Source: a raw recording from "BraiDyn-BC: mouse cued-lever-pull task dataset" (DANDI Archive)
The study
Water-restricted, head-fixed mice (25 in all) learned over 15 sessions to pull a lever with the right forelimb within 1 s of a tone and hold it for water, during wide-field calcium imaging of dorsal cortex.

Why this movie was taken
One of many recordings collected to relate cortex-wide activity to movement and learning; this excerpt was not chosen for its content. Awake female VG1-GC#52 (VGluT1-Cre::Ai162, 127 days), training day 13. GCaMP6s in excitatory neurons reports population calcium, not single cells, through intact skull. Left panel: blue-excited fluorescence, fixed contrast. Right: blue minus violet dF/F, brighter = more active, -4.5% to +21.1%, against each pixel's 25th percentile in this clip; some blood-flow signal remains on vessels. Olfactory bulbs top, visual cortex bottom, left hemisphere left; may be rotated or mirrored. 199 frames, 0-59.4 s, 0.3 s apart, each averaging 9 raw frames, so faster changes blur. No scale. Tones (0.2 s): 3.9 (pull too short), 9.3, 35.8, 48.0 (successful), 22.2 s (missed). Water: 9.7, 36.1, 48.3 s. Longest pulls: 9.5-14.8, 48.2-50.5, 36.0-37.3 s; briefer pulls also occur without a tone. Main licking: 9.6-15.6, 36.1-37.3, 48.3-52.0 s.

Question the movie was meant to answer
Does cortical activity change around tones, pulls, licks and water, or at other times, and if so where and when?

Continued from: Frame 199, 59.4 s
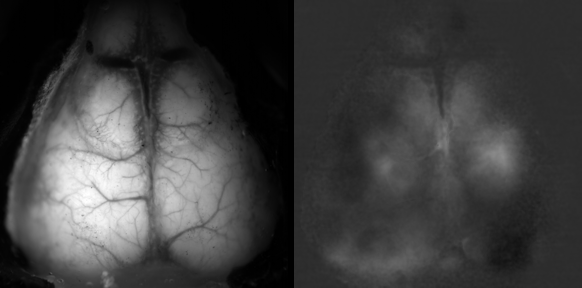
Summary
The dorsal cortex works as paired, connected areas whose excitatory populations switch among a few recurring states, each lasting from under a second to several seconds. In the limb-centred state, presumed limb somatosensory cortex is active on both sides (10.8-14.7, 22.8, 37.5-38.7, 43.5, 49.5-51.6, 57.6 s). It follows body movement closely: limb calcium and the load sensor correlate at r = 0.84 over 2 s bins, against 0.4-0.5 for visual cortex. In the visual state, posterior cortex ignites within about 0.3-0.6 s, then retrosplenial and often frontal areas follow, while limb cortex stays at or below baseline (3.0, 27.3, 33.3, 41.4, 54.6 s). All five bursts fall in 2 s windows of low movement (0.1-0.4 of the session mean). In the midline state, medial frontal and retrosplenial bands rise while limb cortex sinks (29.7, 46.8, 55.2 s). Low states often separate these (29.1, 33.0, 40.2, 54.3 s). Movement and sensory feedback probably drive the limb state; reciprocal and callosal excitation, with inhibition ending bursts, could produce the others, but inhibition was not measured. Midline vessels brighten during most pull and lick bouts, so brain motion or blood flow probably adds to diffuse rises and exaggerates some dips.

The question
Yes, in this clip: activity changes around pulls and licks, and also strongly in stillness; a response to tone or water alone cannot be isolated. After each successful tone, presumed limb and frontal cortex brightened with the pull and licking (9.6, 36.3-36.6, 48.6 s), and a left anterolateral, possibly mouth, focus was briefly strongest at 10.2 s. Limb cortex also rose with untoned pulls at 15.1, 42.7 and 56.3 s, and frontal then limb cortex with the pull and licks at 30.7 s. The missed 22.2 s tone arrived while the mouse was already licking (21.5-22.4 s) and added no distinct response. Visual cortex was active before the 9.3 s tone but rose just after the 35.8 s one. In this mouse on training day 2, ten missed tones gave no consistent visual rise, so that one is weak evidence. The five visual bursts came without tone, water, pull or lick. Tone, pull, water and licking overlap too closely to separate, and five tones are too few to average.

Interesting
1. Visual cortex ignites in five bursts of 10-19%, while the mouse is nearly still. Either side can be stronger (left at 27.3 s, right at 33.3 and 54.6 s), and the right fired alone at 45.0 s. Similar bursts occur in this mouse at rest without tones and in another mouse, so the task is not needed. Spontaneous synchrony or eye movement could cause them. Abnormal large events known in some GCaMP6 lines are usually weak or absent in visual cortex (PMC5604087), so they fit poorly but are not excluded. Pupil and eye tracking, darkness and electrical recording would test it.

2. Four of the five visual bursts were followed 0.9-1.7 s later by a pull (4.1, 28.2, 42.7, 56.3 s), only the first of them toned, with limb cortex turning from suppressed to active. Visual-to-midline-to-frontal activity might be part of the run-up to self-initiated movement. In other mice, cortical activity changes seconds before self-initiated lever pulls (PMC9671502). Confidence is low: pulls are frequent, and the 33.3 s burst was followed by limb activity without a pull. Averaging untoned pulls against random times over the session would test it.

3. Limb cortex is active on both sides during right-forelimb pulls, and the right, same-side cortex is the stronger for seconds (11.1-14.7, 51.6-52.5 s). Left-limb use or posture could cause it, or callosal drive. The timing is fairly sure, the cause is not. Tracking of all limbs would test it.

